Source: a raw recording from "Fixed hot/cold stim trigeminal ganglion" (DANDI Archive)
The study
The authors use two-photon calcium imaging in larval zebrafish while flowing water is warmed and cooled in a fixed sequence, to ask how neurons of the trigeminal ganglion (somatosensory neurons of the head) respond to hot and cold. The description also names the lateral hypothalamus.

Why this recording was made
It is one of several planes (index 4) from fish 60, 5 days old, nac -/-; Elavl3-H2B:GCaMP6s, each with its own run. It was not chosen for its content and may be uneventful. Neuronal nuclei carry GCaMP6s, brighter when calcium rises. The plane is aimed at the trigeminal ganglion; neighbouring brain and ganglia may be in view, and no structure is labelled. 'vglut' in the file name may mean a second label. Single grey panel, 0.434 µm per pixel (about 167 µm wide), 198 frames of 5.4 s (13 raw frames averaged), 0-1073 s, so brief events are blurred. Contrast is fixed; motion and bleaching are uncorrected, and sideways or depth shifts can mimic activity. Water: 24.7 °C at 0 s, 19.9 at 84 s, 24.4 at 113-143 s, 29.3 at 171 s, 32.5 at 235 s, 30.7 at 331 s, 19.7 at 420 s, 18.8 at 502 s, 24.6 at 552 s, 31.0 at 669 s, 30.0 at 769 s, 25.7 at 816 s, 24.4 at 875 s, 18.8 at 975 s, 27.8 at 1029 s, 25.7 at 1057 s, 28.7 at 1073 s.

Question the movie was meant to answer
Does fluorescence of any nuclei change with water temperature, and if so which, when and in which direction, as distinct from tissue movement?

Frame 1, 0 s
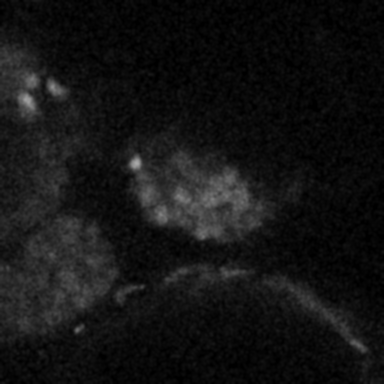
The trigeminal ganglion, a paired cluster of sensory neurons beside the brain, is the head's source of touch, temperature and noxious-stimulus signals. Its neurons send one process to the skin and another into the hindbrain. The compact group of nuclei in mid-field is probably this ganglion: it stands apart from the brain by a dark gap and lies just behind a curved border that looks like the back of the eye. The dimmer tissue on the other side of the gap is then brain, with a rounded lobe near the eye that I cannot assign with confidence, and a few bright nuclei further back, probably in the hindbrain.

In other work on larval zebrafish, some trigeminal neurons are excited by heating, partly through TRP channels, and others by cooling. Here the cycling water tests which cells do either. Firing lets calcium into the cell and then the nucleus, where H2B-GCaMP6s reports it slowly.

At 24.7 °C, most ganglion nuclei share a moderate, uneven glow, while one small nucleus at the brain-facing edge is much brighter. That could reflect ongoing activity or simply more indicator, and one frame cannot separate these. This is the baseline before the first cooling.

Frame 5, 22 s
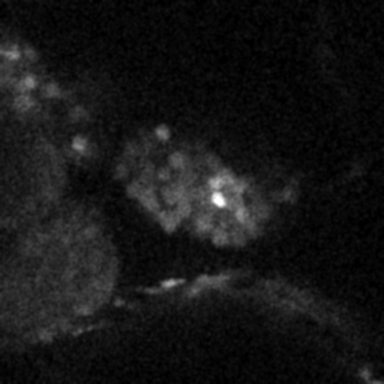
The ganglion is being sampled at a new depth, so these changes cannot yet be read as a temperature response. Its outline lengthens and becomes notched, the border by the eye changes too, and different nuclei come into view behind it, probably in the hindbrain. The shift is spread over all four steps rather than falling in one. A few micrometres, about one nucleus, would be enough.

Several neurons may nevertheless be truly active, because they rise and fall at different times. The bright nucleus at the brain-facing edge fades by 11 s, as one on the edge away from the eye appears; that one peaks at 16 s and is already dimming at 22 s. In the ganglion half farther from the brain, a nucleus brightens at 11 s, peaks at 16 s and fades by 22 s, a second is bright beside it only at 16 s, and a third, a few micrometres away, is by far the brightest at 22 s. A steady one-way refocus would not easily light and extinguish cells in this order. The water has cooled by less than half a degree, so spontaneous firing is at least as likely as cold excitation, and strongly labelled nuclei crossing the focus remain possible.

My 0 s baseline therefore applies only to the level imaged then.

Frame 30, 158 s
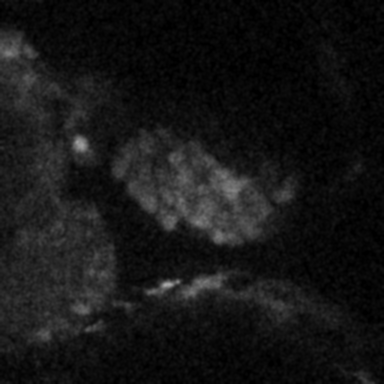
A scattered set of trigeminal neurons is now firing in brief, separate bouts, and several of them fired together at the first cold minimum. Between 76 and 93 s, at about 20-21 °C, at least five nuclei are bright at once: the far-half neuron that was brightest at 22 s, lit again in the same place, the nucleus on the edge away from the eye, two at the brain-facing tip, and a weaker one in mid-ganglion. The ganglion outline barely changes meanwhile, so calcium transients now explain these better than the refocusing I favoured earlier.

That cluster could be a response to falling or low temperature, but several of the cells also fire outside the cold. A neighbour farther from the brain flares at 65 s and again at 125-136 s, the edge nucleus lights a third time at about 142 s, and single nuclei in mid-ganglion flash at 120 and 136 s, these later bouts with the water back at about 24 °C. Spontaneous firing, or touch from flow or fish movement, would fit them. At 158 s, with the water warming through roughly 27 °C, the ganglion is uniformly quiet, with no heat response evident.

The brain changes more slowly: hindbrain nuclei blur and the lobe's texture shifts, probably from depth drift. That drift also clouds the brightening of the isolated nucleus beside the brain after 87 s.

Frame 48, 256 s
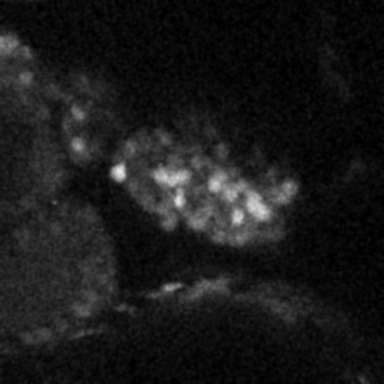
A subset of trigeminal neurons has now been strongly recruited near the hottest water, the first change here that looks like a heat response. Until about 218 s, with the water at 27-31 °C, the ganglion shows only isolated bouts: a mid-ganglion nucleus at 180 s, and at 196 s the far-half neuron that had fired at 65 and 131 s. Both flash again at 229 s. A nucleus at the brain-facing tip lights by 223 s, at 32 °C, brightens further by 234-240 s and stays bright. Then, almost entirely in the step from 251 to 256 s, more than half of the distinguishable nuclei, in both halves, brighten together, while neighbours between them stay dim. The brain lobe does not brighten, so this is not a general gain in signal.

Heat-gated TRP channels probably drive some of these cells, and the tip neuron may have a lower threshold. The main group lags the 32.5 °C peak at 235 s, perhaps because tissue warms late and nuclear calcium rises slowly, but a struggle or touch could also fire many neurons at once. Modest depth drift may reveal the second nucleus beside the brain and some at the ganglion edge, but hardly the whole flare. Recurrence on the next heating would test this.

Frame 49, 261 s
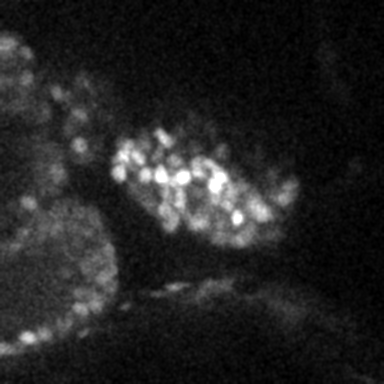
The heat-period flare has spread through nearly the whole trigeminal ganglion in one 5 s step, and the brain has begun to change with it. Almost every nucleus that can be followed in the ganglion brightens and none clearly dims. Recruitment is strongest in the brain-facing half: nuclei around the tip neuron, dim at 256 s, light up, and several in the middle become the brightest in the ganglion. The tip neuron itself hardly rises further, and the elongated bright group in the far half barely changes, so cells differ in timing rather than sharing one gain change.

The water is still near 32 °C and no longer rising, so this synchrony could be a delayed response to noxious heat. A struggle triggered by the heat, firing touch-sensitive neurons, would fit equally well.

The brain lobe, which had not brightened by 256 s, now does, with distinct nuclei along its eye-facing border, and so does the wall facing the ganglion. That may be central activity, but the tissue by the eye also changes shape in this step, so a depth shift probably contributes. The largely preserved ganglion outline makes refocusing alone an unlikely cause of the ganglion flare.

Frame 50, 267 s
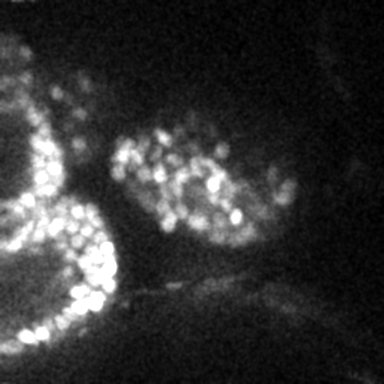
A large population of brain neurons has probably fired almost together, completing a rise that began one frame earlier, after the first trigeminal flare at 256 s. Nearly every nucleus around the rounded lobe, and in the brain wall facing the ganglion, goes from faint to very bright in about 5 s. The nucleus-poor cores, probably neuropil, look dark only by comparison. Refocusing alone fits poorly: the lobe's outline holds and the isolated nuclei beside the brain stay in place without brightening. The tissue by the eye is still changing shape, so a small depth shift may add some nuclei.

The hindmost brain in view does not join in, so this is regional. Recruitment this dense looks less like selective thermosensory relay than seizure-like firing, which in zebrafish seizure models begins with an abrupt jump in neural activity (PMC6707163) and which heat can provoke in larvae in other work, or than spreading depolarization. A strong arousal or escape response remains possible.

The ganglion as a whole is level with 261 s rather than declining. More of its nuclei brighten than dim, but the tip neuron and several in the middle fade while two in the far half stay at the top of the range. So ganglion onset precedes the brain's, but their peaks nearly coincide. The lobe brightening at 261 s now looks more like the onset of this event than depth drift.

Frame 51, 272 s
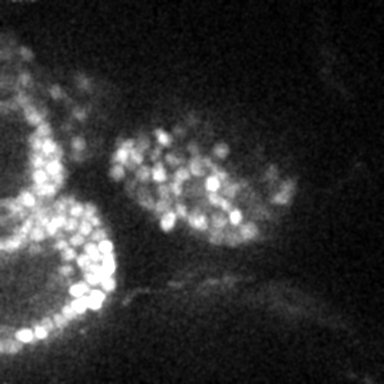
The brain-wide burst has passed its peak and is starting to subside: most nuclei in the lobe and in the wall facing the ganglion dim modestly, and none of the still-dark hindmost brain is recruited. A rise within about one or two frames followed by a gradual fall suggests a brief synchronous discharge. Nuclear calcium clears slowly and H2B-GCaMP6s follows it slowly, so the glow can outlast the firing. The lack of further spread weakens the spreading-depolarization idea, though one frame cannot exclude it or a seizure. The nuclei along the lobe's eye-facing border remain saturated, so their own decline cannot be judged.

In the ganglion, the tip neuron and many others fade, while the two far-half neurons stay bright, at the limit of the display, and one on the eye-facing edge brightens slightly. These probably have prolonged or later firing, with the water still near 32 °C. The ganglion moves sideways by only about 0.1 µm, but the thin strand beside the lobe changes shape, so a slight focus change may explain some small differences.

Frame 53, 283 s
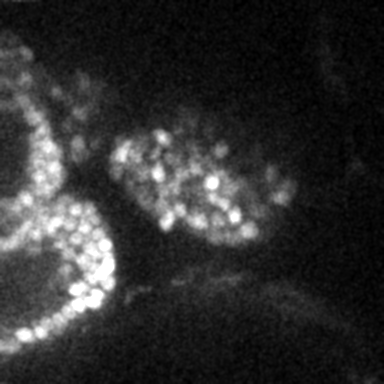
The synchronous brain burst is still subsiding, with no second discharge. Nuclei in the wall facing the ganglion and in the upper part of the lobe dim progressively, and the hindmost brain stays dark. This gradual decline fits calcium slowly clearing from the nuclei and the slow decay of H2B-GCaMP6s after one brief event. It makes a repeating seizure or a spreading wave less likely. Many nuclei along the lobe's eye-facing border remain saturated, so they may have peaked higher or may still be firing.

In the ganglion, most of the recruited neurons keep fading although the water is probably still above 31 °C, so they are not simply tracking temperature. Adaptation to heat, or a brief struggle that fired touch-sensitive cells, could explain this. One of the two far-half neurons stays near its earlier brightness while the other fades slightly, making prolonged firing most plausible in the first. Some nuclei at the brain-facing end also blur, so a small depth shift may exaggerate their dimming.

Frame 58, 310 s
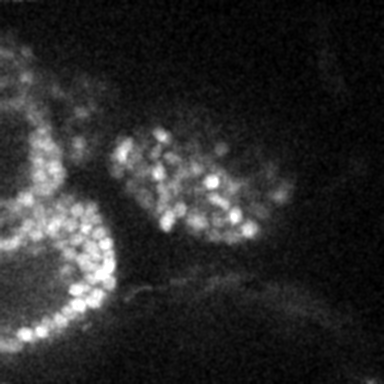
The brain is recovering only slowly, with no second burst. Nuclei in the wall facing the ganglion dim steadily, most clearly toward the hindbrain, and the lobe fades more gently. The lobe's eye-facing border is now less saturated and separates into individual nuclei, so those cells are declining too. More than 40 s after the peak, though, most of the lobe remains bright. Slow H2B-GCaMP6s decay after one brief discharge, my earlier account, probably cannot explain all of this. Continued firing or delayed calcium clearance is likely, and a lasting depth change could contribute.

The ganglion's decline has slowed, and different cells now carry it. The tip neuron that lit first at 223 s has faded to about half; the nucleus now bright at the tip lies about 9 µm from it and was recruited only in the flare. Both bright far-half neurons stay at or near the limit of the display. One nucleus near the far end climbed from 261 to 305 s, after the main flare, so recruitment was not simultaneous. The one on the eye-facing edge also peaked near 305 s. With the water still near 31 °C, the persistent set could be firing tonically to warmth, or simply hold more indicator. The coming cooling should help separate these.

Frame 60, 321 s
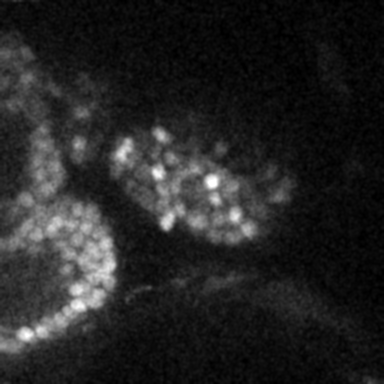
The brain's prolonged activation is now ending more quickly. Nuclei across the lobe and the wall facing the ganglion dim together, steeply in both steps after 310 s, and the lobe's eye-facing border loses most of its saturation. A nearly level stretch from about 290 to 310 s followed by a fall that steepens this late fits sustained firing that has now subsided, letting nuclear calcium clear, better than slow reporter decay alone. The water has barely cooled from about 31 °C, so cooling is unlikely to be the trigger; the network has probably fatigued, or inhibition has caught up.

The ganglion declines more gently. The brightest far-half neuron stays at the limit of the display, so its own fall cannot be judged, while the one on the eye-facing edge and two nearer the far end dim. Their smaller loss argues against bleaching or a general loss of signal as the cause of the brain's fall, but still cannot separate tonic warmth firing from high indicator content. The elongated far-half group shrinks to one round nucleus and the strand beside the lobe changes, so a slight depth shift may add to the dimming.

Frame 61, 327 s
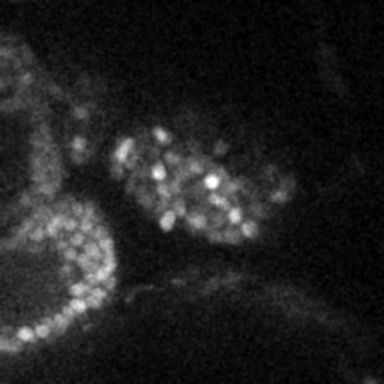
The brain keeps dimming as its activity subsides, along the same smooth course as in the steps before. In the wall facing the ganglion, nuclei fade toward a faint, even texture, and a distinct nucleus where the wall meets the lobe disappears. Refocusing contributes little here: the ganglion moves sideways by less than a tenth of a micrometre, the tissue by the eye barely changes, and the relative contrast between nuclei and their surroundings does not drop in either the wall or the lobe. Wall nuclei probably lose their outlines because their calcium is falling toward that of the tissue around them. Nuclei on the lobe's eye-facing border stay sharp and dim together. The simplest reading remains that firing has ended and nuclear calcium is clearing.

Most bright ganglion neurons dim only slightly, and the brightest is still at the limit of the display. There is no new recruitment while the water stays near 31 °C. The tip's paired nuclei now look like one elongated nucleus, and a second spot appears beside a mid-far-half neuron. Both are more likely slight refocusing than firing, though a small transient in the second spot is possible.

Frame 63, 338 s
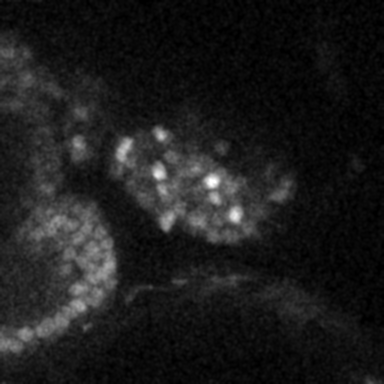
The brain is now clearly recovering from its prolonged activation. Across the lobe, nuclei dim in both steps but stay individually resolved at 338 s, even along the eye-facing border, where the last very bright cells fall to the level of their neighbours. That fits falling nuclear calcium better than refocusing. The isolated nuclei beside the brain nearly keep their brightness, which argues against a general signal loss. The wall facing the ganglion fades furthest and fastest, so its neurons probably stopped firing first or were driven less strongly at the end.

In the ganglion, one neuron near the far end dims sharply by 332 s, and the neuron on the edge facing the lobe dims by 338 s, while the brightest far-half neuron and the bright nucleus at the tip hold nearly steady. A nearby far-half nucleus, the one that flashed at 65, 131, 196 and 229 s, brightens modestly at 332 s and only partly fades by 338 s, probably another of its bouts. The water has only just started to cool from 30.7 °C, but these mixed directions do not yet show a temperature response.

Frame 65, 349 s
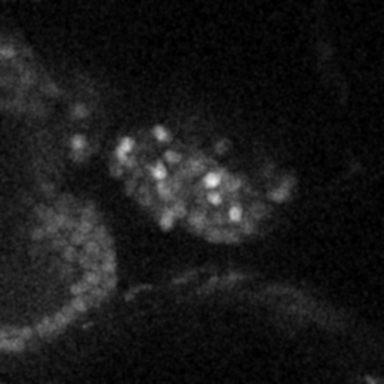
The brain is returning toward its resting state, with nuclear calcium still falling across the lobe. Nuclei dim in both steps, including the chain along the eye-facing border, and the wall facing the ganglion is now barely visible. The decline began before the water cooled, so cooling, now probably under way, is not needed to explain it, though it could hasten it. The lobe keeps its outline, but its nuclei are less distinct and some change shape by 349 s, so a small depth shift probably exaggerates the last step.

The ganglion does not follow the brain: its brightest far-half neuron is nearly steady, while the far-half neuron nearer the far end and one in the brain-facing half dim modestly. A small nucleus below the one on the edge away from the eye brightens at 349 s. It could be an early cooling response, but the tip pair separates into two nuclei again in the same frame, so refocusing is at least as likely. No broad response to cooling is evident yet.

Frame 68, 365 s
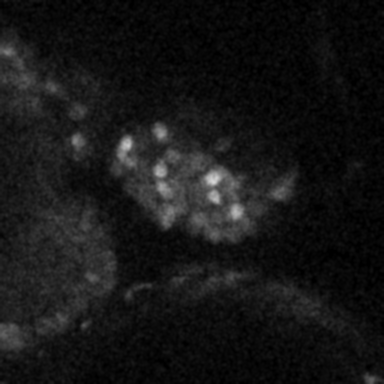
The brain lobe has lost most of what remained of its heat-period activation, probably as firing falls to rest and calcium leaves the nuclei. It dims in each step, most visibly from 349 to 359 s, until the population is a faint, even texture. One nucleus near the side facing the ganglion barely fades and now stands out, so that cell is probably still active or rich in indicator. The water is probably passing from about 28 to 26 °C, so cooling may hasten a decline that began earlier. Because the other nuclei also lose their outlines, and small nuclei emerge in the brain toward the hindbrain, depth drift probably contributes.

The ganglion shows no broad cold response. Its brightest neurons stay bright with slight dimming, while one in the brain-facing half becomes more distinct, perhaps through refocusing. The small nucleus I flagged at 349 s as a possible early cooling response has already dimmed, which argues against sustained cold-driven firing.

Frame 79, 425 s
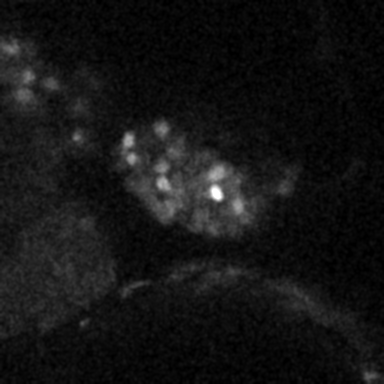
One trigeminal neuron has begun firing strongly as the water nears its cold minimum, the best candidate yet for a cold response. This far-half cell, next to the previously brightest neuron, stays moderate through 398 s, begins to rise at 403 s, jumps by 409 s at about 21 °C, and is the brightest in the ganglion at 425 s. Its immediate neighbours do not rise with it, so refocusing alone is unlikely. It sits where the neuron that fired at 22-33 s and again at the first cold minimum, 76-93 s, lay, and is probably the same cell. The second tip nucleus, close to one that also glowed at 76-93 s, peaks at 398 s at about 22 °C. Cold-gated channels could drive both, but the first of these bouts came at 24 °C, so spontaneous or touch-evoked firing remains possible.

The formerly brightest far-half neuron and the one nearer the far end dim during cooling, as expected if they had been firing tonically to warmth. The first also broadens into an elongated pair, so depth drift could explain its loss.

The brain lobe and the wall facing the ganglion have sunk below rest: they are about 30% dimmer than before the burst, even compared with 0 s, when the tissue by the eye showed a similar depth. The hindmost brain, which did not join the burst, is not depressed. Such a deficit fits quiet following an exhausting, seizure-like discharge, though bleaching during the bright phase could also lower the signal.

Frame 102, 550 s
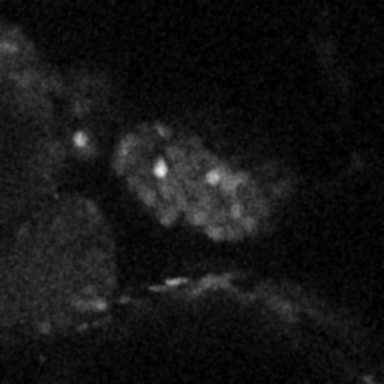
The trigeminal candidate for a cold response stops firing while the water is still cold, and two other neurons fire instead. The far-half neuron that was brightest at 425 s falls to a moderate level by 447 s and is lost among its neighbours by 490 s, although the water stays near 19-20 °C until after 502 s. Its loss, while the neuron beside it stays bright, fits nuclear calcium clearing after one bout of about 25 s. It cannot be signalling steady cold: it could be a rapidly adapting cell driven by falling temperature, but spontaneous or touch-evoked firing is also likely. The nucleus on the edge away from the eye then fires at 496-507 s, at the coldest water, and the far-half neuron that flashed repeatedly early on fires at 512-517 s as rewarming begins.

Slower changes look mostly like depth drift. In the brain-facing half, one nucleus of a vertical pair brightens steadily while its partner fades out. The tip pair blurs, hindbrain nuclei disappear, the isolated nucleus beside the brain strengthens, and the tissue bordering the eye changes shape as the water rewarms. The upper nucleus's rise might include some activity, but it began in the cold.

The brain lobe shows no population response to sustained cold or rewarming. It is slowly regaining signal, but remains about 20% dimmer than before the burst.

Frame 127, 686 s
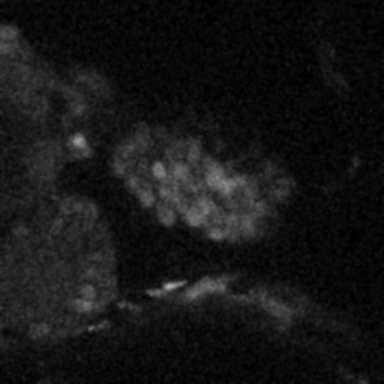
The trigeminal ganglion and brain do not repeat the first heating's massive discharge, although the water has rewarmed from about 25 to 31 °C. That brain burst glowed for over a minute, so a comparable one would show. This weakens a simple heat-driven account, but the earlier flare came near 32.5 °C, so a higher threshold, adaptation or a chance struggle all remain possible. The lobe is also still about 13% dimmer than before the burst, so its network may not yet have recovered.

One far-half trigeminal neuron flashes at 599 s, at a steady 25 °C, and is gone by about 610 s; the bright neuron near it rises slightly just afterwards. The first is the cell that fired at 512 s and repeatedly early on, in cool, warm and hot water, so it does not code temperature.

The bright brain-facing-half neuron that strengthened during cooling now fades steadily from about 594 s, as the water warms. It could be cold-excited and lose its drive on warming, which makes my drift explanation at 550 s less secure. Yet the bright far-half neuron also dims and merges with its neighbours, so slow refocusing still fits both.

By 686 s, several mid-ganglion nuclei and some along the lobe's border are slightly brighter and more distinct. This could be weak warm activity, but the sharper outlines favour a small depth shift.

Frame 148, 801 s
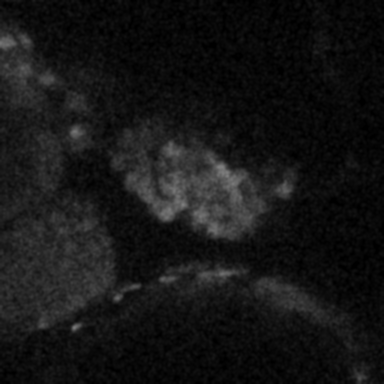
The trigeminal ganglion and brain stay without a mass discharge through the whole second warm period, about 30-31 °C until after 769 s. Warmth at this level is therefore not sufficient for the earlier burst, although this heating never reached 32.5 °C.

Only isolated activity appears. The far-half trigeminal neuron that fired at 599 s, and repeatedly before, flares at 724 s and again strongly at 779 s; each bout is over in about 10 s. Beside it, the far-half neuron that had fired at the first two cold minima lights at 773-779 s, in water still above 29 °C, which argues against it being cold-specific. A single nucleus on the brain lobe's eye-facing border is bright at 763 s and lost by 784 s. Such short bouts in warm water suggest spontaneous or touch-evoked firing rather than temperature coding.

Depth drift explains most slower changes: between 724 and 741 s the tissue bordering the eye changes shape, and afterwards the lobe's nuclei vanish, hindbrain nuclei emerge and a cleft opens in the ganglion. The far-end nucleus that brightens from 741 s probably enters focus too. The fading brain-facing-half neuron is now lost, so its possible cold preference remains untested.

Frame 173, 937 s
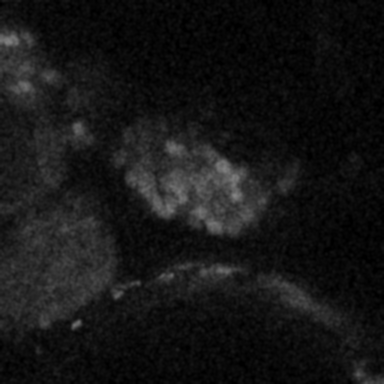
A few trigeminal neurons fire briefly as the water cools, but the ganglion as a whole does not respond. At 817-822 s, with the water near 25.5 °C after a quick fall from 30 °C, the nucleus on the edge away from the eye, one in the brain-facing half and the frequently firing far-half neuron flash within one frame of each other, while most neighbours do not; all are dark by 844 s. The edge neuron lights again in place at 882-893 s, at about 23 °C, and the far-half neuron at 899-904 s, at about 22 °C; both are quiet by 915 s. Focal, repeated bouts within an unchanged ganglion outline indicate calcium transients rather than refocusing.

Falling temperature could drive the edge neuron: apart from the great flare, its clear bouts have all come in water at about 26 °C or cooler, at 16, 76, 142, 501, 822 and now 888 s. But it stays silent as cooling continues to about 20 °C, and it may simply leave focus when the tissue is warm. The far-half neuron fires at any temperature, so spontaneous or touch-evoked firing fits it better.

By 937 s a few far-half nuclei look slightly sharper, and hindbrain nuclei change, probably through slow drift. The fading of the far-end nucleus by 822 s is also consistent with drift, though its firing may have ended. The brain lobe shows no population response to cooling and is almost back to its pre-burst level.

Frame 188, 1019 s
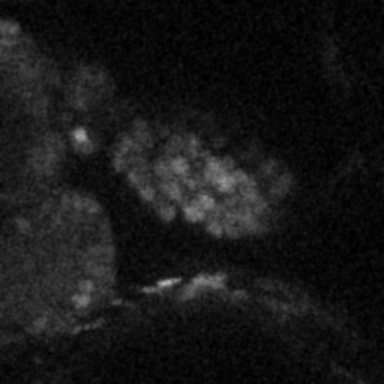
The trigeminal ganglion stays largely silent through a second passage to about 19 °C, with no population cold response. The far-half neuron and the tip nucleus that were bright near the two earlier cold minima do not fire in this one, so neither responds reliably to cold. Nuclei there and in the brain lobe hold nearly steady to 980 s. The exception is the other far-half neuron, the one that has flashed throughout the recording: it flickers weakly at 975 s, becomes very bright at 991 s, as rewarming begins, and is back to its neighbours' level by 1002 s. Its neighbours and the ganglion outline barely change, so this is a real, brief calcium transient. Because the same cell has fired in cool, mild and hot water, early warming need not be the trigger.

Between 1002 and 1019 s, with the water warming from about 25 to 27 °C, ganglion nuclei become separately visible and several mid-ganglion ones brighten, while nuclei appear at the lobe's eye-facing border. Warm activity is possible, but the eye border changes shape and hindbrain nuclei disappear, so refocusing explains most of it, including probably the brightening of the isolated nucleus beside the brain at 1002 s. Rapid warming probably moves the tissue or its mount itself, mimicking a warm response.

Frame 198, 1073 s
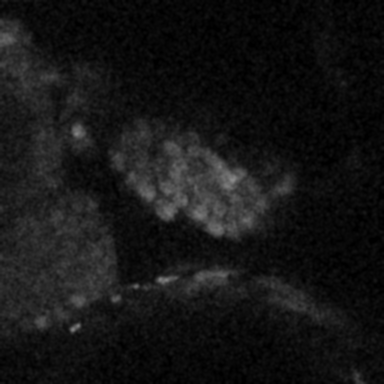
The trigeminal ganglion gives no clear temperature response in this last interval; the tissue is mainly being sampled at a different depth. A pair of mid-ganglion nuclei on the edge facing the eye stays bright through 1046 s, while their neighbour across the notch fades. By 1057 s the pair dims and the neighbour returns. The lobe's border nuclei then drop out and the tissue by the eye thins and changes shape by 1073 s, so reciprocal focus changes explain this better than firing.

The pair's dimming near 25.7 °C could look like warm drive being lost, but it does not recover at 28.7 °C. The shift undoes the one seen during the warming to 1019 s. It proceeds as the water cools and levels off in the last two frames, after rewarming starts, so the focus plane itself probably follows water temperature with a short delay. That further weakens warm activity as the cause of the brightening at 1019 s.

Across the recording, individual ganglion neurons clearly fire, but none here shows a proven, repeatable temperature preference. One far-half neuron fires at every temperature; the edge neuron fires only in water at about 26 °C or cooler outside the great flare, a preference that focus could mimic. The ganglion and brain discharge near 32 °C remains the strongest event; heat may have triggered it, but one occurrence cannot establish that.

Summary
Trigeminal ganglion neurons carry touch, temperature and noxious signals from the head to the hindbrain; firing admits calcium, which nuclear GCaMP6s reports slowly. Before the second warming (0-158 s), single neurons fired in brief bouts, and at least five were bright together at the first cold minimum (76-93 s). Near the first 32.5 °C peak, a neuron at the brain-facing tip lit by 223 s, more than half of the ganglion flared at 256 s, and nearly all of it at 261 s. Nuclei across the brain lobe and the wall facing the ganglion began to rise at 261 s and peaked at 267 s, while the hindmost brain in view stayed dark. The brain stayed bright until about 310 s, then fell steeply before the water cooled much. It then sank about 30% below its pre-burst level and took about eight minutes or more to recover. Later coolings and the second, milder heating (up to 31 °C) evoked only isolated bouts, many from one far-half neuron (512, 599, 724, 779, 822, 899 and 991 s). Focus shifts probably explain most slow changes.

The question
The movie answers this partly. Nuclear fluorescence certainly changes: ganglion nuclei, then brain nuclei, brighten at 251-267 s near the hottest water. The speed, the cell-to-cell differences and the largely kept outlines argue against movement alone, and the lobe's core looks dark then only because the nuclei around it are bright. Heat is a plausible trigger, but the event occurred once, lagged the peak, was absent at 30-31 °C (669-769 s), and did not occur in three other planes of this fish given nearly the same water. Movement is a serious confound: the focus plane follows temperature (correlation about 0.75 outside the burst), so slow warm or cold changes cannot be trusted here. Two neurons active at both of the first two cold minima were silent at the third, and one also fired above 29 °C. The neuron on the edge away from the eye fired only at about 26 °C or cooler outside the flare, which is suggestive. In the other planes, some ganglion neurons do fire in both heatings, and one brightens at all three coolings, so this plane is atypical rather than evidence against temperature coding.

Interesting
1. The ganglion flare starts about one 5.4 s frame before the brain's, though their peaks nearly coincide. Sensory input may have recruited the brain, or one struggle or heat-provoked seizure-like discharge engaged both. The order of onset is fairly secure, the cause is not. Faster imaging with tail tracking, and repeating the heating after trigeminal ablation, would separate these.

2. The brain regions that burst, and not the hindmost brain, were dimmer than before for minutes afterwards, matched for depth and cold. Quiet after a seizure-like discharge would explain this and the plateau then collapse at 290-330 s; bleaching is less likely because the signal came back. Confidence is moderate. A calcium-independent nuclear marker and field-potential recording would test it.

3. One far-half ganglion neuron fires brief bouts throughout, at about 19 to 32 °C (for example 16, 65, 131, 196, 229, 512, 599, 724, 779, 822, 899 and 991 s). It may be spontaneously active or touch-sensitive. The bouts and their common position are secure; the cell type is a guess. Stopping the flow, paralysing the fish, and applying controlled touch would discriminate.

